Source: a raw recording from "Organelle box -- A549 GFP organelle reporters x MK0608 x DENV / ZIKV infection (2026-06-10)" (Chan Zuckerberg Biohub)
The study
Live human A549 lung adenocarcinoma cells carry one GFP organelle marker and one mCherry virus reporter. Wells combine MK-0608, an inhibitor of viral genome replication, or its solvent DMSO with no infection or the matching virus.

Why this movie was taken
It is one field of well 06, uninfected with 30 µM MK-0608, a drug control without virus. Other movies show uninfected DMSO and dengue-infected wells with DMSO or drug. Top left: GFP-G3BP1, a stress-granule marker (maximum projection, may not span the cells' depth). Top right: label-free phase, one plane. Bottom left: mCherry pAL40, a dengue infection sensor; from general knowledge, such sensors are anchored in the endoplasmic reticulum and move to the nucleus when cut by viral protease. Bottom right: merge, GFP green, mCherry magenta. 0.352 µm per pixel. Only four frames, at 0, 6, 12 and 18 h after the first, so cells may move, divide or detach unseen. Spinning-disk confocal; fixed contrast, gamma 0.7, bright parts can saturate; no bleaching, drift or focus correction. Fields of one well may overlap. Nobody chose this field for what it shows.

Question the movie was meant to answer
Without virus but with the drug, how are G3BP1 and the sensor distributed, and do they or the cells change over 18 h?

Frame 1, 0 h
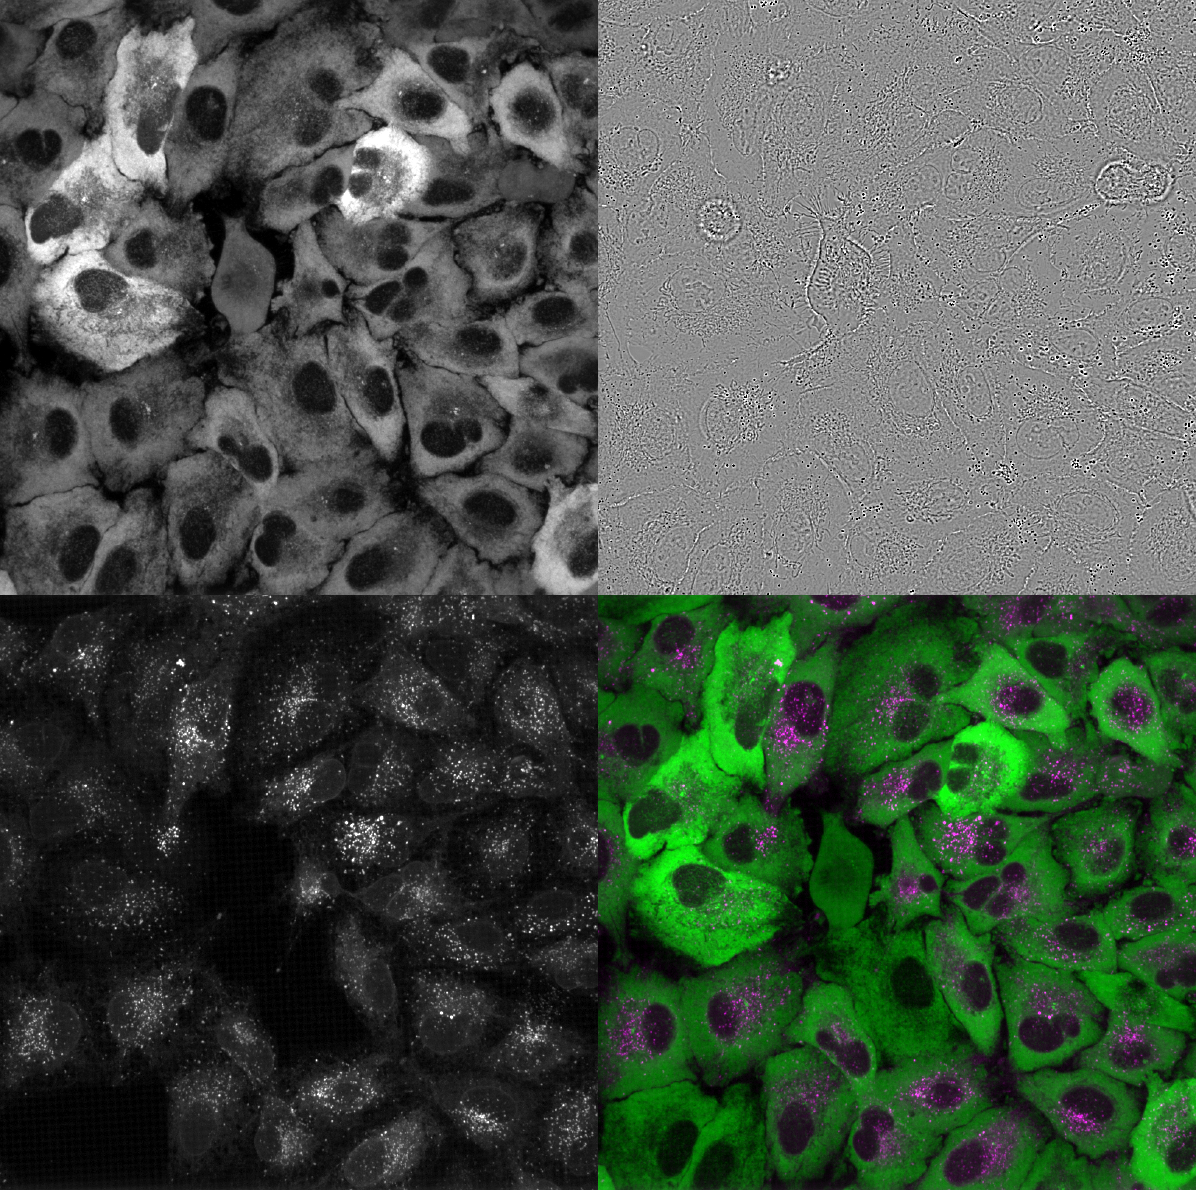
These A549 cells form a nearly confluent epithelial sheet in which two reporters watch separate steps of a viral encounter. G3BP1 is an RNA-binding protein that normally stays dissolved in the cytoplasm. When stress stalls translation, it condenses with released mRNA into stress granules. The pAL40 sensor should stay on ER membranes until dengue protease cuts it, sending mCherry to the nucleus. MK-0608, a nucleoside analogue, blocks the viral polymerase. With no virus here, the field asks whether the drug alone disturbs either reporter or the cells.

At the start the cells look unstressed. G3BP1 fills the cytoplasm smoothly and is excluded from nuclei, with only a few tiny perinuclear specks in some cells, too sparse for a clear stress-granule response. Its level varies several-fold between cells, probably from uneven expression. The sensor marks faint cytoplasm and nuclear rims, as an ER protein would, but also many juxtanuclear puncta, possibly mCherry gathered in lysosomes. No nucleus fills with sensor, so there is no sign of cleavage, though several cells show little or no sensor and cannot report.

The sheet is dividing under the drug. One cell has rounded up into a phase-bright dumbbell about 28 µm long, with a waist and with G3BP1 throughout both halves, as expected in late mitosis while the cleavage furrow closes and before nuclei re-form. A spindle-shaped cell beside the central gap also lacks nuclear exclusion, keeping only a faint dim patch in its middle. It has drawn in from its neighbours, leaving retraction fibres in phase, so it is probably in mitosis too, although one frame cannot settle this. Elsewhere, several cells have paired or lobed nuclei.

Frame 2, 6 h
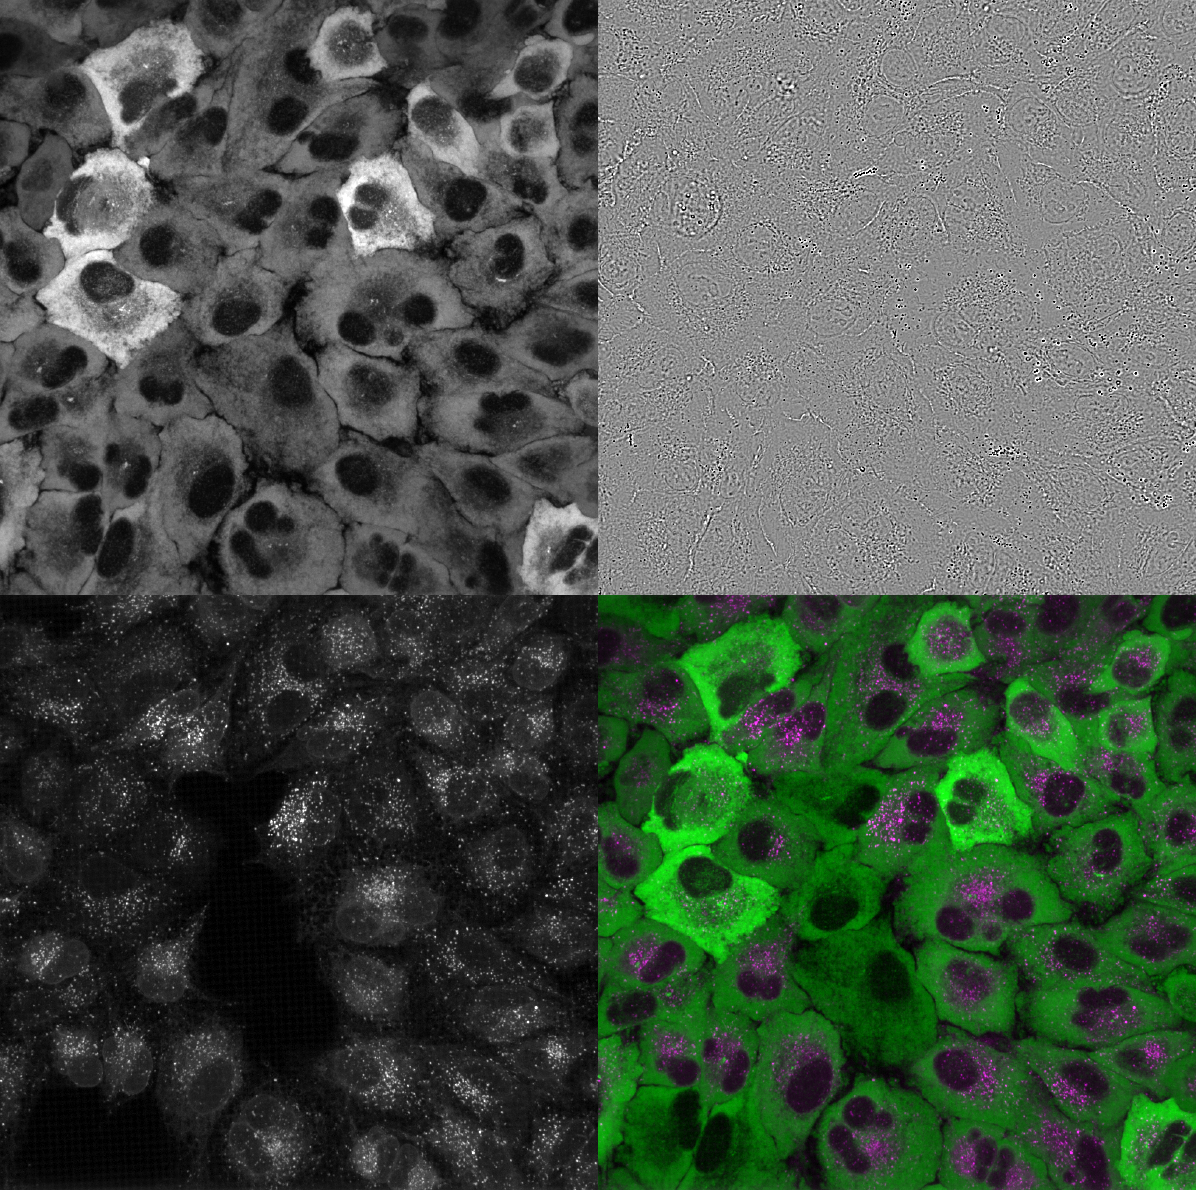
The sheet keeps spreading and dividing under MK-0608, with no sign of stress. Cells have filled most of the central gap. The spindle-shaped cell that lacked nuclear exclusion and sensor is gone; two sensor-negative cells with clear nuclei now lie near its site, beside the larger sensor-negative cell seen before. This supports mitosis, because nuclear-envelope breakdown lets G3BP1 mix throughout the cell, although this division went unseen. The cell that was cleaving at 0 h has also flattened back into the sheet, where its daughters can no longer be told from their neighbours.

G3BP1 remains smooth in the cytoplasm, with only sparse specks and short streaks, so no stress-granule response appears. The sensor keeps its juxtanuclear puncta and nuclear rims. Faint haze over some nuclei may be overlying ER, and no nucleus stands out as it should after cleavage.

One high-G3BP1 cell now has a crescent nucleus bent around a round body, which phase already showed over that cell at 0 h; it may be an engulfed neighbour or corpse, or a rounded cell lying on top. Multilobed or multiple nuclei remain common, but uninfected DMSO cells of this experiment show them as well, so they do not need the drug.

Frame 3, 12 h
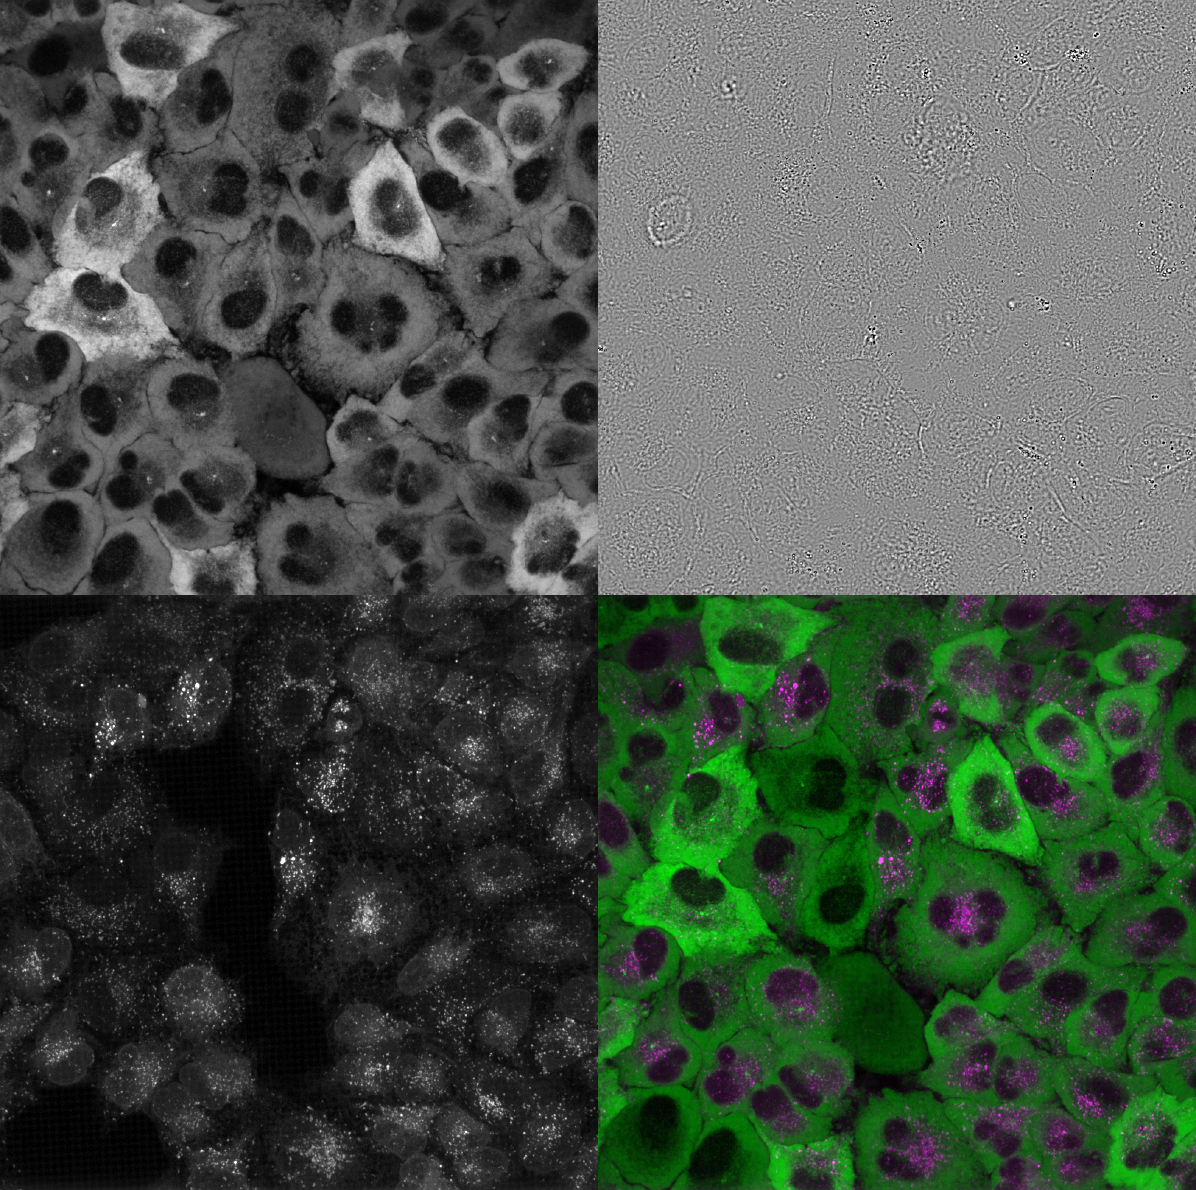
Under MK-0608, cells still appear to be cycling, with no sign of stress. The large sensor-negative cell, spread with a clear nucleus at 6 h, has drawn in to a smooth oval about 44 by 36 µm, and its dim G3BP1 now fills the former nuclear area except for a faint mottled patch. It has probably entered mitosis, losing its nuclear envelope while the chromosomes still hold G3BP1 out, but without a DNA marker early death remains possible. Its two neighbours also remain sensor-negative, as expected of a related family.

A smaller, sensor-positive cell near the large binucleate one may be in metaphase. Its G3BP1 is smooth apart from one dark bar, and its sensor puncta form two clusters about 8 µm apart on either side of that bar, where vesicles collected at the spindle poles would flank a chromosome plate seen edge-on. The coarse, out-of-focus granular mass over it in phase could instead belong to a dying cell.

G3BP1 elsewhere stays dissolved, with only one or a few juxtanuclear specks per cell. In a large cell with several nuclear lobes, the sensor puncta that lay beside the lobes at 6 h are packed more tightly between them, where centrosome-directed lysosomes would collect. Haze over some nuclei is too weak to suggest cleavage.

The crescent nucleus has rounded to a notched oval as the phase-visible body shifted to that cell's edge. The body was probably pressing on the nucleus, but engulfment is now less certain; an overlying cell is equally plausible.

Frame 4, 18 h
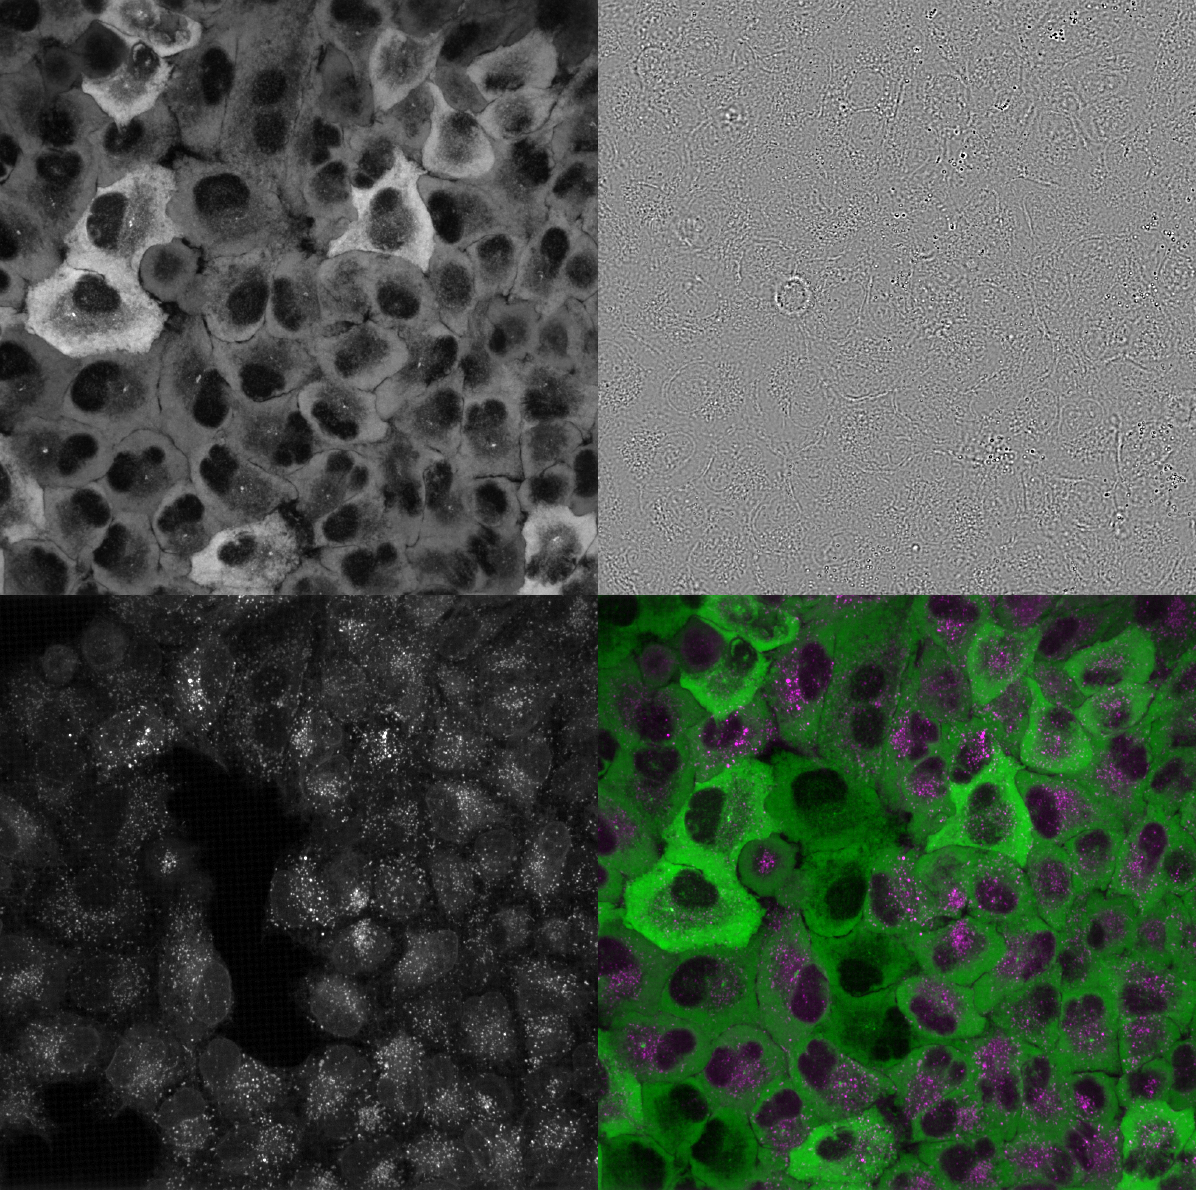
The cell suspected of mitosis has probably completed division, so MK-0608 does not fully block the cell cycle here. Where the oval cell lay, two smaller sensor-negative cells now have clear nuclei, as expected once daughters rebuild their envelopes and G3BP1 is excluded again. With the two older neighbours, the patch goes from three cells to four within almost the same area, which fits division better than arrival of new cells. The large multilobed cell is no longer recognizable. Smaller cells occupy its place, two with sensor puncta facing each other, so it may also have divided, but this is a guess. The sheet is far more crowded, with roughly 80 cells in view against about 50 at the start.

G3BP1 stays dissolved with sparse specks, and the sensor remains in puncta and faint ER haze without strong nuclear mCherry. In a dengue-infected DMSO field of this experiment, by contrast, nearly all measured nuclei had filled with sensor by 12 h and some cells carried large G3BP1 granules. Over 18 h the drug alone triggers neither response here; its effect on division rate needs matched counts in DMSO.

The conspicuous phase-visible body is no longer at its old place in the notched-nucleus cell, where only a fainter, smaller outline remains. A smaller round body, about 12 µm across, now lies beside a neighbour that was spread at 12 h and has since rounded up. If it is the same body, it was overlying rather than engulfed, but the frames cannot link the two.

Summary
In these A549 cells, G3BP1 would condense into granules if stress stalled translation, and the sensor should send mCherry to nuclei if dengue protease cut it. MK-0608 targets the viral polymerase, so in uninfected cells neither reporter should respond, and neither visibly did. From 0 to 18 h, G3BP1 stayed smooth in the cytoplasm with sparse specks. The sensor stayed in juxtanuclear puncta, faint ER haze and nuclear rims.

The sheet itself changed. Cells closed most of the central gap by 6 h and were smaller and more crowded by 18 h, rising from roughly 50 to 80 in view. One rounded, dumbbell-shaped cell was caught cleaving at 0 h. In the central sensor-negative patch, the spindle-shaped cell at 0 h, with G3BP1 filling its nuclear area, was replaced by two cells at 6 h. The large neighbour looked similar at 12 h and was replaced by two smaller cells at 18 h. Both sequences fit mitosis: G3BP1 mixes in when the envelope breaks down and is excluded again in daughters, although cleavage in this patch fell between frames. A small cell at 12 h, with sensor puncta on both sides of a G3BP1-free bar, may have been in metaphase.

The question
Largely answered for this field. All four frames show the same distributions: diffuse cytoplasmic G3BP1 without a clear stress-granule response, and sensor in puncta and ER-like haze without strong nuclear signal. The absence is meaningful because the reporters can respond: in a dengue-infected DMSO field of this experiment the diffuse sensor signal was about tenfold higher in nuclei than around them at 12 and 18 h, against about onefold here, and bright G3BP1 granules were several times more numerous, whereas uninfected DMSO fields resembled this one. Cells divided and crowded together, so the drug does not fully block the cycle. Brief granules could be missed between frames, sensor-negative cells cannot report, and the slight rise in nuclear haze may be overlying ER in a thicker sheet. Four frames of one field cannot show whether MK-0608 slows division.

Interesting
1. The central sensor-negative cells go from two to three to four while keeping G3BP1, and their patch keeps nearly the same area. Probably a clone lost or silenced the sensor (fairly confident; neighbours could have moved in). Frequent imaging with lineage tracking, then sorting these cells and testing transgene DNA and mRNA, would separate loss from silencing.

2. Sensor puncta cluster beside nuclei and, at 12 h, between the lobes of one large cell. In the infected field, puncta remain even after the haze has moved into nuclei, so they behave as a separate pool. This may be acid-resistant mCherry accumulating in lysosomes, as known for mCherry fusions cut inside lysosomes (PMC3931630), which would add background to the readout (moderately confident). LAMP1 staining, a lysosomal dye and an uncleavable sensor would test it.

3. Paired and lobed nuclei are common. A large cell near the field's upper edge appears to keep two nuclei at all four times, while the large multilobed cell is unrecognizable by 18 h. Some cells may have failed cytokinesis; since such nuclei are present at 0 h and also in uninfected DMSO wells, this is probably a trait of the line, though a drug effect on their frequency is untested. A DNA and membrane marker, imaged every few minutes with and without MK-0608, would show how they arise and whether they divide.

